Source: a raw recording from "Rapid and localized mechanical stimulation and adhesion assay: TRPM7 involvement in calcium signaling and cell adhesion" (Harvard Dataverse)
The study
The authors vibrate the soft gel beside human umbilical vein endothelial cells (HUVECs) with a glass probe and image intracellular calcium. One series varies the gel coating (full, low or no fibronectin); another compares TRPM7 siRNA with non-targeting siRNA.

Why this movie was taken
It is one of many single-field recordings, from the uncoated condition of the coating series: 20 kPa polyacrylamide, no crosslinker, no fibronectin, no siRNA, 37 C. Left: DIC. Right: same field, YPet/ECFP ratio of the Cameleon calcium sensor (higher = more calcium); log colours: blue <=1.5, cyan 2.0, green 2.7, yellow 3.7, red >=5. Brightness follows sensor fluorescence; colour in dim areas is unreliable. 40x widefield; pixel size not recorded (about 0.4 µm, inferred). 18 unevenly spaced frames, at 0, 30, 60, 90, 120, 220, 225, 232, 241, 247, 255, then every 30 s to 465 s. The stimulus falls between frames 5 and 6 (120-220 s): the probe was set about 6 µm from the cell edge, briefly vibrated (about 207 Hz) and lifted. This was not filmed, and the probe's position and exact time are unknown. Fluorescence was smoothed and background-subtracted, without bleach or drift correction.

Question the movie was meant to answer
Does the calcium ratio differ before and after the vibration in a cell on uncoated gel, and if so where and for how long?

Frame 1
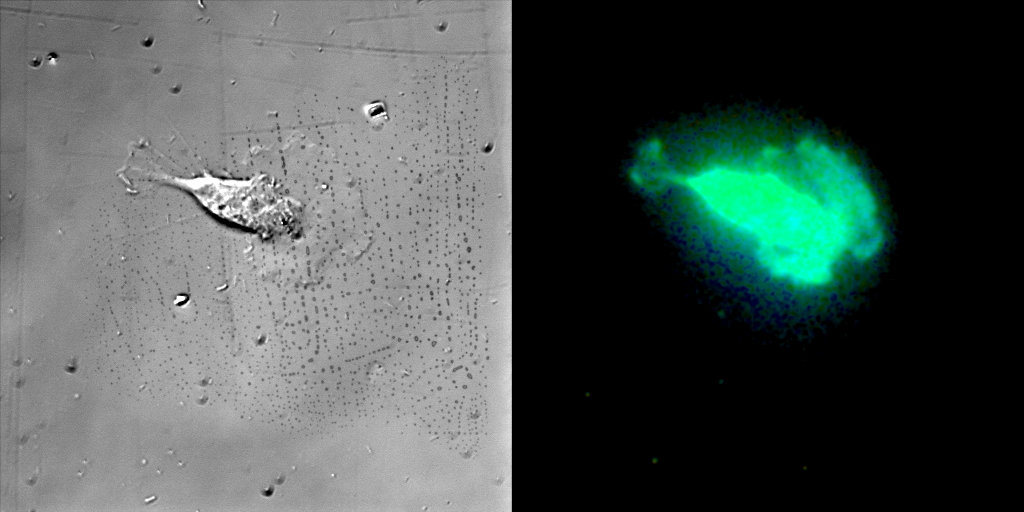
A single HUVEC sits on a 20 kPa gel that offers it no fibronectin, yet it is attached and polarized. A thick spindle-shaped body narrows at one end into a process with a small fan-shaped tip, and a broad, thin lamella spreads from the granular opposite end. Its footholds are probably serum proteins or matrix it secreted itself; one frame cannot show which way it is crawling, if at all.

Endothelial cells normally keep cytosolic calcium near 100 nM by pumping it out across the plasma membrane and into the ER. In other work, force opens stretch-sensitive channels, with TRPM7 a candidate here, and ER release can amplify the entry. Cameleon reports this because calcium-bound calmodulin folds the sensor and raises YPet/ECFP. Vibrating the gel asks whether substrate motion can trigger that rise when integrins lack a fibronectin coat to grip.

Before stimulation, the cell looks at rest: the ratio lies between about 2.0 and 2.7 throughout, with no hot spot or wave front. It is slightly lower in the granular end and lamella than in the body near the process, a shallow difference that may be real or reflect sensor and background effects in thin regions. The speckled halo outside the cell is too dim to interpret. Later frames must show whether this baseline is steady.

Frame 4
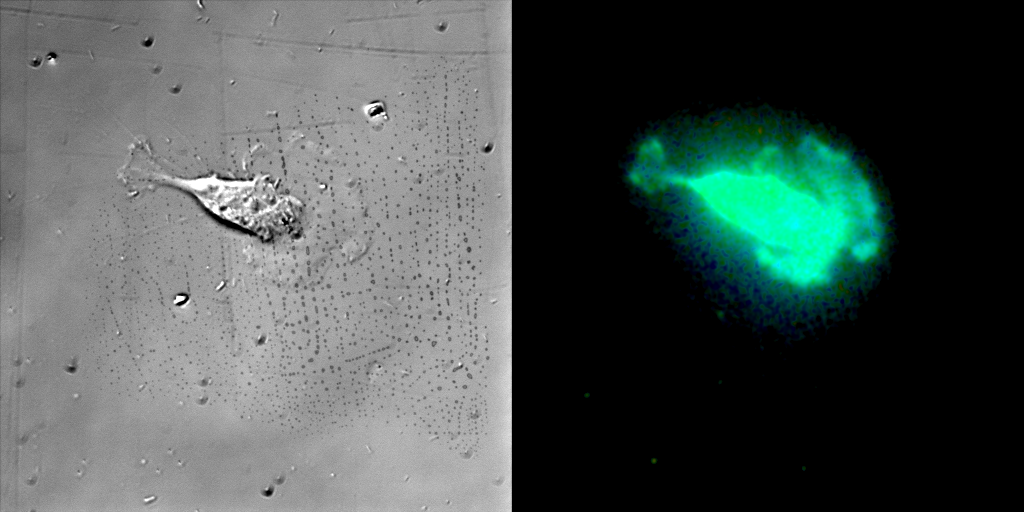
The cell holds its resting calcium while its edges keep moving. Across these four pre-stimulus frames (the last at about 90 s on the recording schedule), the body's ratio stays near 2.2-2.3, with no spike, spreading wave or lasting hot spot. Leak and pumping are therefore probably in balance. A slightly higher strip switches from one flank of the body to the other between frames, as a small misalignment of the two sensor channels would produce, so I would not read it as local calcium entry. The shallow body-to-lamella difference persists at about 0.1 in every frame, so it is more than flicker, although background error in thin regions could still produce it.

The broad lamella is remodelling: its ruffles change shape, the sheet wrapping the far side thins and grows patchier, and a lobe at its far margin becomes compact and brighter without a clear ratio rise, suggesting locally thicker cytoplasm. The part of the sheet flanking the granular end keeps its extent, so the thinning is regional. The fan-shaped tip ruffles too. Actin-driven protrusion and retraction on weak adhesions probably explain this, yet the body does not advance, so the crawling direction remains open.

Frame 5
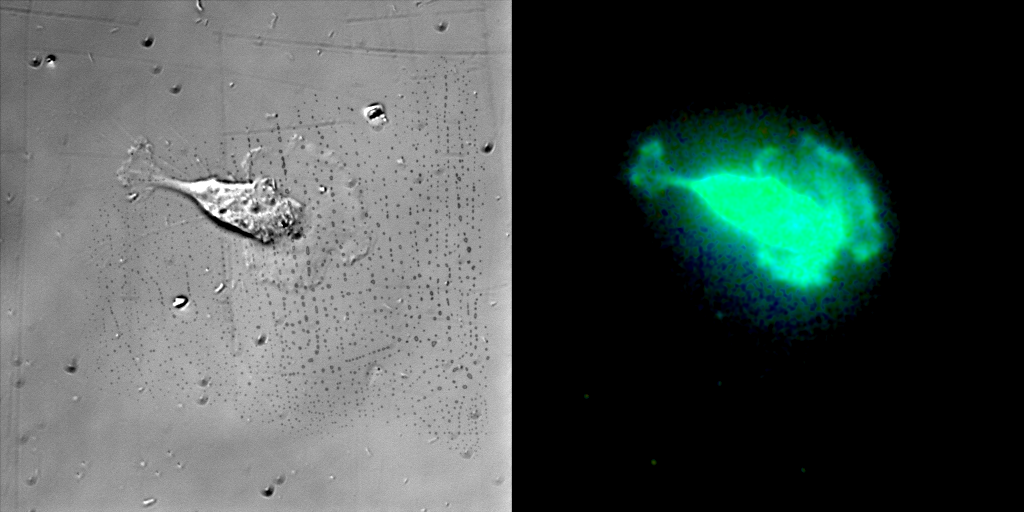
The cell reaches the last frame before the stimulus (about 120 s on the recording schedule) still at resting calcium. The body's ratio again lies between about 2.0 and 2.7, with differences no larger than the earlier frame-to-frame flicker. Five unstimulated frames now show no spontaneous spike, although a transient shorter than the 30 s spacing could have been missed. A sustained rise after the gap would therefore stand out from this baseline, but a brief response within the unfilmed 100 s could be over before imaging resumes.

The lamella keeps ruffling. The compact lobe at its far margin has loosened and dimmed back into the surrounding sheet, while a curved fold beside the body has become sharper. The lobe's reversal fits a passing ruffle, probably actin lifting and then relaxing a weakly anchored edge, rather than lasting growth. These shape changes occur without a clear calcium change, and the body stays in place.

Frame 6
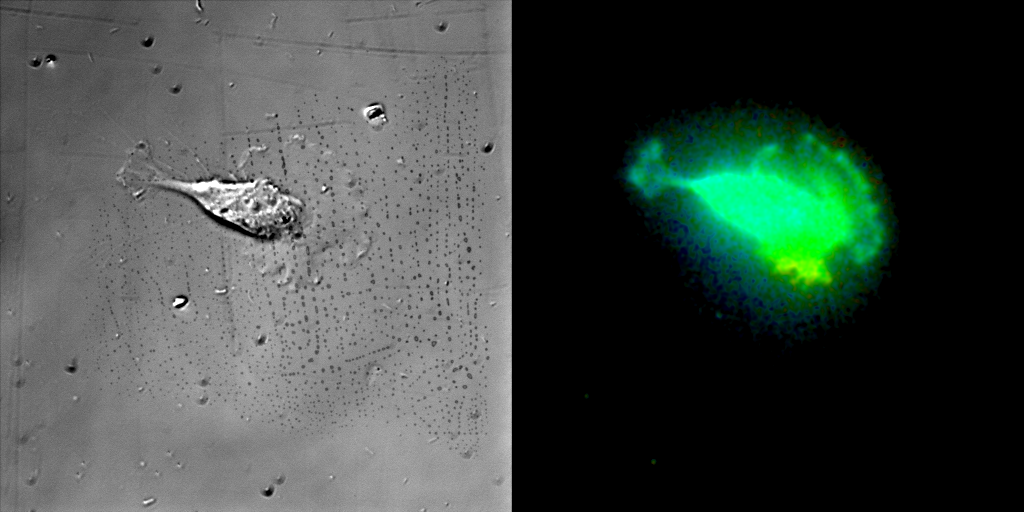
The cell now has raised calcium along its lamellar side in the first frame after vibration (about 220 s on the recording schedule). Cameleon's ratio is highest in the lobe flanking the granular end, about 3.0 with patches to 3.2-3.5 against 2.2 before. It grades to about 2.7 where the lobe meets the body and 2.4 in the granular end. The thin sheet wrapping the far side is up too, from about 2.2 to 2.5, while the mid-body, process and fan-shaped tip stay at rest. Equally dim regions beside the process barely change, so neither misalignment nor dimness explains the pattern.

The gradient suggests calcium entry or release centred near the lobe, with a weaker rise across the whole lamella; a thin sheet's high surface-to-volume ratio would exaggerate both. In fibronectin-coated HUVECs a similar vibration usually raised calcium cell-wide, needing stretch-activated entry plus ER release, while the minority of local responses lay near the probe (PMC3203865). Other cells in this series respond on the same side of the field, so the probe was probably near this lobe. This frame may still be the remnant of a wider response, and the channel is unknown.

The lobe, steady before the stimulus, has lost about a quarter of its bright area and folded into ragged ruffles, so the vibration or the calcium rise probably made it retract.

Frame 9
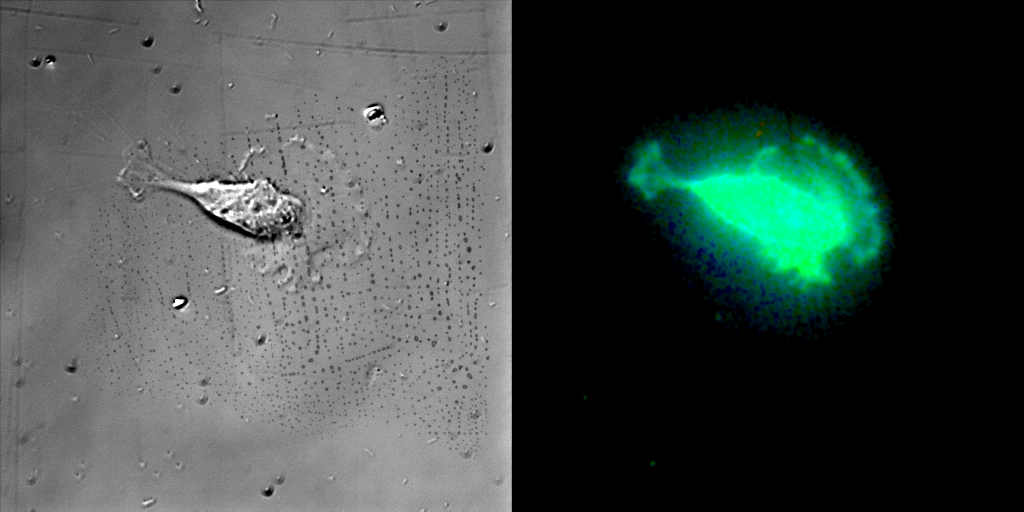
The cell clears most of its calcium rise within about 12-21 s (roughly 220 to 241 s on the recording schedule). In the lobe flanking the granular end, Cameleon's ratio falls from about 3.0 to 2.7 within 5 s and to about 2.35 by 232 s, where it holds at 241 s; about four-fifths of the excess over rest has then gone. The granular end settles from 2.4 to about 2.25. The sheet wrapping the far side fades in parallel, from 2.5 to about 2.35 at 232 s and 2.26 at 241 s, and the mid-body and fan-shaped tip never rise in turn.

The previous frame therefore caught a response already falling, not its onset; its true peak and earlier spread remain unknown. Simultaneous decline without a travelling wave suggests that the calcium source had largely shut off, with plasma-membrane and ER pumps, probably helped by diffusion into the larger body, removing the excess. The lobe keeps its ragged shape while its ratio drops, so folding alone is unlikely to explain the signal. Whether calcium came through TRPM7, another channel or a small membrane leak remains unresolved.

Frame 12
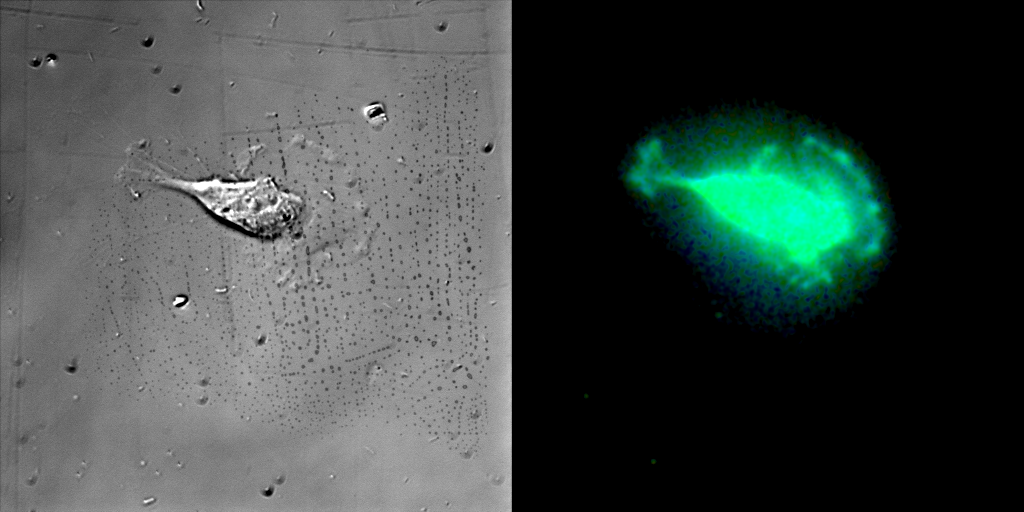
The cell is back at resting calcium during this interval (about 241 to 285 s on the recording schedule). Cameleon's ratio in the lamellar lobe reads about 2.2 at 247 s and 2.3 at 255 and 285 s, close to the adjoining body's 2.2-2.25. The sheet wrapping the far side is also level with its pre-stimulus 2.2. The small dip and rebound shift lobe and body in the same direction, so they are flicker rather than a second rise. The visible tail therefore lasted roughly 20-35 s after filming resumed, most of it in the first 12 s. No secondary wave or plateau follows, which argues against prolonged calcium entry or a persistent membrane tear, though a leak that quickly resealed remains possible.

The lobe begins to thin by 255 s and by 285 s its outer part has broken into separate ruffle-like patches: its bright area is now about a third of its pre-stimulus value, while the faint outline shrinks much less and the body stays put. The sheet is therefore emptying of cytoplasm more than pulling in its edge, probably as actin collapses on weak adhesions. The lobe was steady before stimulation, so a delayed consequence of the vibration or calcium rise is plausible, though not shown.

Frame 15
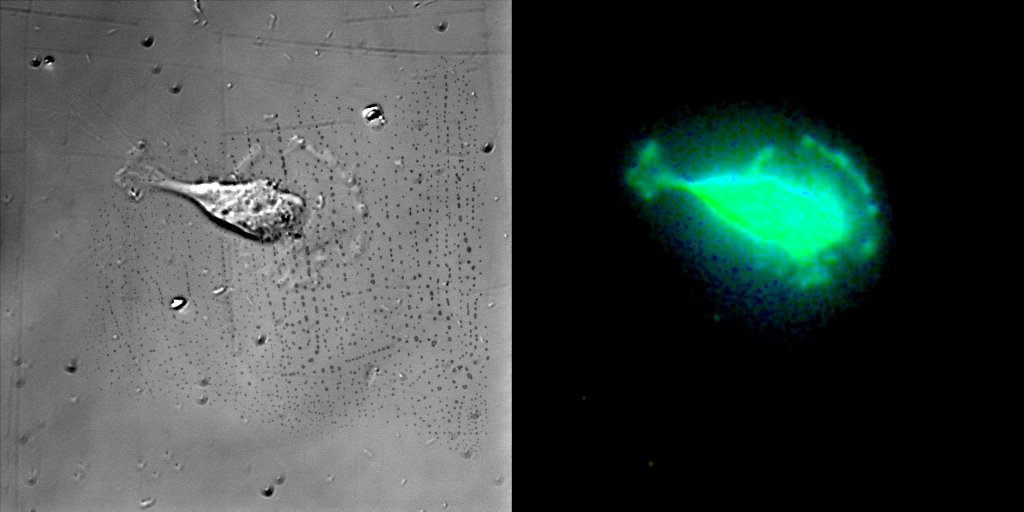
The cell holds resting calcium from about 285 to 375 s on the recording schedule. Cameleon's ratio stays near 2.2-2.5 through the body, and the lamellar lobe that responded earlier no longer stands above it. At the end, one flank of the body reads slightly high while the opposite flank reads low. Such paired edges point to a small shift between the sensor channels, not new calcium entry. At this 30 s sampling there is no second spike or oscillation, so pumping and leak are probably back in balance. The stable baseline and intact body also make lasting membrane damage less likely.

The lamella keeps remodelling without a matching calcium change. Ruffle patches along its far margin merge into a narrower, more continuous arc, and the former responding lobe remains broken into faint patches beside the granular end. Actin is probably reorganizing this weakly anchored edge. The body and its process stay in place, so ruffling still produces no net crawling.

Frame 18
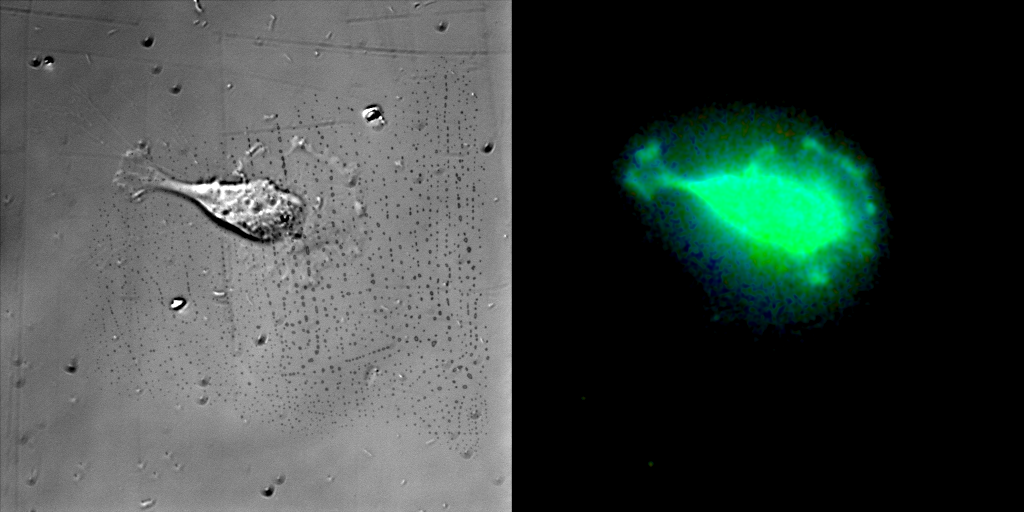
The cell shows a second, weaker local calcium rise at the end of filming, in thin lamella beside the lobe that responded earlier. Between the body's flank and the former lobe, Cameleon's ratio climbs from about 2.15 at 375 s to 2.4 at 405 s and 2.6 at 435 and 465 s (recording schedule). The body edges up by less than 0.1, and equally dim regions on other sides of the cell by about 0.1 or less. Bleaching or background error should affect those regions alike, so local entry or release is likelier, although the patch is dim. It is still up in the last frame, so its duration is unknown.

This need not be a late effect of vibration: another uncoated cell in this series shows stronger lamellar rises before stimulation and again minutes later at the same spot. In other cells, self-generated traction evokes local calcium flickers through Piezo1 (PMC6685976), and a retracting, poorly anchored sheet could do something similar.

The lobe gathers into a compact patch while the far arc thins and its margin draws in by about 2 µm (inferred scale). The body has not advanced. This uncoated cell therefore showed a modest, lamella-centred rise after vibration that faded within about 20-35 s of filming resuming, then this fainter one; one cell cannot identify the channel or establish how fibronectin affects the response.

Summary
Endothelial cells keep cytosolic calcium low by pumping it out of the cell and into the ER. Force can open entry channels or trigger ER release. Here a single polarized HUVEC adheres to gel without a fibronectin coat, probably through serum or self-made matrix. From 0 to 120 s (recording schedule) its Cameleon ratio stayed near 2.2-2.3 while its lamella and fan-shaped tip ruffled. In the first frame after the unfilmed vibration, 220 s, calcium was raised along the lamellar side: about 3.0 in a lobe flanking the granular end, 2.5 in the thin sheet wrapping the far side and 2.4 in the granular end, with the mid-body, process and tip at rest. The lobe fell to about 2.35 by 232 s and was near the body's level by 247-255 s, as pumps and diffusion presumably removed the excess. No travelling wave or plateau followed, but a weaker local rise appeared beside the former lobe from 405 s and persisted to 465 s. The lobe folded, thinned and broke into patches, but the body kept its place and spindle shape.

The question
Partly answered. The ratio does differ: five frames from 0 to 120 s show a resting baseline, and 220 s shows a rise that is strongest in one lamellar lobe, weaker across the rest of the lamella and the granular end, and absent from the mid-body, process and fan-shaped tip. About four-fifths of the lobe's excess is gone within 12-21 s of filming resuming and nearly all within 20-35 s. A fainter rise to about 2.6 returns beside the lobe at 405-465 s. Onset, peak, initial spread and total duration fell in the 100 s gap. The probe position is not logged, but other cells in the series respond on the same side of the field, so the lobe was probably nearest. Vibration is the likely cause but not proven, because another uncoated cell shows local lamellar rises without stimulation. One cell cannot show fibronectin dependence.

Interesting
1. The lobe that responded held its extent before stimulation, lost about a quarter of its bright area across the gap and about two-thirds by 285 s. The far sheet was already thinning before the stimulus. I am fairly sure of the lobe's change and its timing, but not whether strain tore weak adhesions or calcium-activated myosin pulled the sheet in. Two other uncoated cells also show a disrupted lamella at their response site. Imaging actin and paxillin with and without vibration, with calcium buffered by BAPTA, would separate these.

2. Calcium rose along the lamella while the opposite tip stayed at rest. In fibronectin-coated HUVECs vibrated by a similar device, most responses were cell-wide; blocking ER release or actomyosin left mainly local ones near the probe (PMC3203865). This cell may therefore have had entry without ER amplification, or the frame may show the slow-clearing remnant of a wider response. I am confident of the gradient and unsure of its origin. Fast imaging through the stimulus, with the probe moved to the other end and with calcium-free medium or thapsigargin, would test this.

3. The late rise beside the former lobe is local, so bleaching or background error is an unlikely cause, though the patch is dim. It may be spontaneous: traction-driven calcium flickers occur in other cells (PMC6685976). An unstimulated cell followed as long, a calcium-insensitive Cameleon and a myosin inhibitor would settle it.

